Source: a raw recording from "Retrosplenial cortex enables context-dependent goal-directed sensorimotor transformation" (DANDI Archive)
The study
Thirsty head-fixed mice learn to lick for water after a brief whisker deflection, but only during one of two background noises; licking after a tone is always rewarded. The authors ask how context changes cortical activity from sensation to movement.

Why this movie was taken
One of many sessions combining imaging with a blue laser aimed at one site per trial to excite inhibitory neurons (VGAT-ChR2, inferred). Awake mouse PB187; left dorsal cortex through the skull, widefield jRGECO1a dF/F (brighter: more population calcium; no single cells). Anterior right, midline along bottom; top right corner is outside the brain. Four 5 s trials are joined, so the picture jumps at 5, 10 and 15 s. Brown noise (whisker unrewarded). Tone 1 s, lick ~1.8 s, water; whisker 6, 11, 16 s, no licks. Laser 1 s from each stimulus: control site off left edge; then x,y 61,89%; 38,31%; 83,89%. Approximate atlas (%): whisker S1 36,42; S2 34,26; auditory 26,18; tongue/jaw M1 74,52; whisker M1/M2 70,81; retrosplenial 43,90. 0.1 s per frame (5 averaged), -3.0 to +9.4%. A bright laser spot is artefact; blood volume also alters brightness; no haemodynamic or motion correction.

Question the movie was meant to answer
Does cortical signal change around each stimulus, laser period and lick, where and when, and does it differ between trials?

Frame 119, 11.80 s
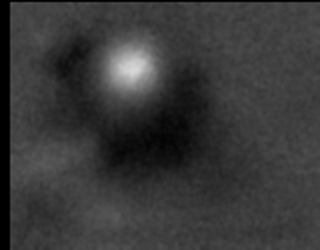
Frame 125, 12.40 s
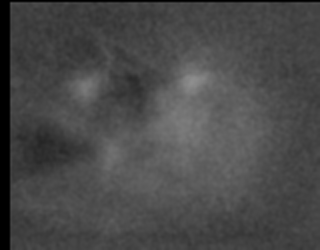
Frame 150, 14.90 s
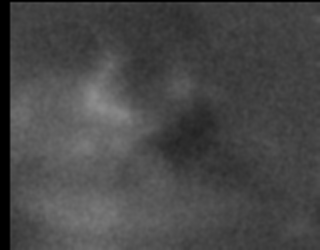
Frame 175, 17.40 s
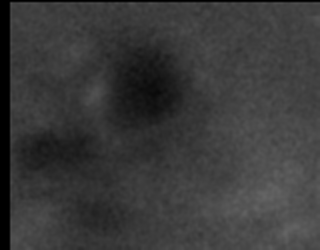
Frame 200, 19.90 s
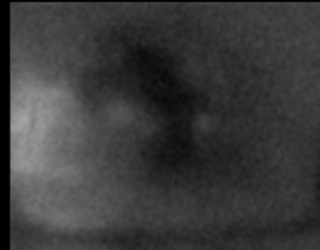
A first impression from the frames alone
One sensorimotor corridor appears as a bright band, a spontaneous dark band, and a dark band during the frontal laser. Seen: with no laser, a long oblique zone is near the display floor at 14.2 s. A bright band lies along much the same axis at 15.9 s, and a two-lobed dark band follows it at 17.0 s during the frontal laser. The bright S1 and motor pair at 0.5 and 5.1 s shares the axis. Known: sensory and motor maps of a body part are reciprocally connected. Inference: the corridor may be one module that switches on or off as a unit, and the laser may tip it into its natural off state rather than impose a new pattern. The spontaneous pause looks as deep and as wide as the laser-period dimming, so single-trial attribution to inhibition is weak.

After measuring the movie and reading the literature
Two cortical dark patches are probably not one
In one mouse, a brief natural dark patch over the mouth area of the cortex and one dimming during a laser aimed at frontal cortex look alike at a glance, but in this single example they differ in place and timing, so a single circuit switching off is not supported.

What cannot be settled comes first: this laser site has one trial, none of the five opened movies repeats it, and no haemodynamic correction is available. Any causal statement about the laser is inference.

The three oblique bands are real. At 14.2 s, laser off, a dark zone at the display floor covers 10.6 mm2 of tongue/jaw and anterolateral cortex. At 15.9 s a bright band is its near mirror image (r = -0.76). At 17.0 s, as the laser ends, a two-lobed dark band covers 5.4 mm2. The reader is right that the spontaneous pause is as deep and wider, and that one laser frame alone is weak evidence for inhibition.

The single-module reading is not supported. The 14.2 and 17.0 s maps correlate at 0.28, which half of unrelated pairs exceed; the best laser frames reach 0.49-0.58, still exceeded by 11-20%. Whisker motor cortex is spared in the pause (-0.3%) and deeply dim at 17.0 s (-2.1%); tongue/jaw S1 does the reverse. In five of five calcium movies the orofacial core follows tongue/jaw M1 (0.85-0.94) more than whisker motor cortex (0.35-0.58).

Timing also differs. Whisker motor cortex stays low for eight frames, at most two elsewhere in the clip. A drop as large occurs in 0 of 490 overlapping laser-free windows, and in 0 of 104 that start as high; at the orofacial core it occurs in 30 of 490.

Several measurements oppose my reading. The dimming is strongest 1.1-1.4 mm from the beam mark, and weak at the mark. Whisker motor cortex covaries with the lateral lobe without laser (0.48-0.82), so the late lateral dimming may be propagated, not independent. Rebound at laser offset is inconsistent in other movies, and one control-site trial shows it (2.77%). With ten or more modes the laser frame is unremarkable. One calcium movie of this mouse fluctuates little more than tdTomato (0.35 vs 0.30).

I therefore hold, at 0.65, that an ordinary orofacial fluctuation and a separate laser-period dimming of whisker motor cortex share part of their territory. That the dimming is optogenetic inhibition is inferred.

The source paper already reports, as averages, motor-area dimming on whisker motor inhibition and orofacial correlations at rest. Spread and rebound of photoinhibition and joint orofacial dimming are known. Baseline subtraction over joined trials can alter depth and map correlation but not within-trial drops. What is left is a caution: compare single laser trials with matched spontaneous windows.

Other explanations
1. Laser suppression propagated through coupled areas, including the late lateral and orofacial parts (about 0.2): for, (b) and (e) and the onset order; against, the lateral lobe shows no offset rebound (225 of 691 windows as large) and lasts 0.4 s beyond the laser.
2. One corridor module tipped into its natural off state (about 0.05): for, shared obliqueness and r 0.49-0.58 in 4 laser frames; against, different deepest areas, loose core to whisker-motor coupling in 5 of 5 calcium movies, different kinetics.
3. Laser dimming wholly spontaneous, a fall from the burst at 15.5-15.9 s (about 0.07): for, n = 1 and wide laser-free dims exist; against, 0 of 104 matched-start windows.
4. Haemodynamic or motion signal (about 0.03 for the fast features, more for slow depth): against, frame 143 region goes from -2.4% to +1.2% in 0.3 s; tdTomato fast spatial fluctuation is 0.30 vs 0.66 here. For: the same-mouse rec_16214059 has only 0.35, hardly above tdTomato, and tdTomato also shows wide covariation (raw r 0.73).

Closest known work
Nearest: PMC13313688 (opened). Same data set, averaged motor-area dimming with wM1/2 inhibition and orofacial correlation network; differs in averaging. Left as new: only a single-trial illustration that the two patterns differ, no new phenomenon.
PMC6892606 (opened): VGAT-ChR2 inactivation spreads about 1 mm beyond the light and rebounds at offset; spikes, not widefield.
PMC8285666 (opened): tjS1 and tjM1 dim together after whisker stimulus; stimulus-locked average, not spontaneous.
PMC5328594 (opened): spontaneous cortical motifs reflect intracortical connectivity; no laser.
PMC8457825 (abstract only): off-target effects of inactivation.
Vanni and Murphy 2014: seen only in a reference list, not opened.

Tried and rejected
Axis alone (131, 135, 149 deg): weak, since centres and areas differ. Single-frame template matching: random templates already reach 0.54-0.85 in the same-mouse laser-free movie; 143 (0.90/-0.90) stands out, 171 (0.72) does not. Projection on 10-20 modes: no discrimination. Offset rebound as a laser signature across trials: rejected as general evidence because it is inconsistent over 5 laser movies. Frame-mean removal pushes correlations negative by construction, so both versions are given. Laser-free at 14.2 s is true, but it is 2.2 s after an S2 laser trial, so an after-effect is not excluded.
PROCESSING: subtracting each pixel's 25th percentile over four joined trials sets 'dark' relative to a baseline raised or lowered by other trials; it can change depth and map correlations, but not the within-trial drops. The floor clips frame 143. 0.1 s averaging and smoothing cannot create the bands. No band crosses a joint, except that the clip choice of one trial per site is an excerpting limit.

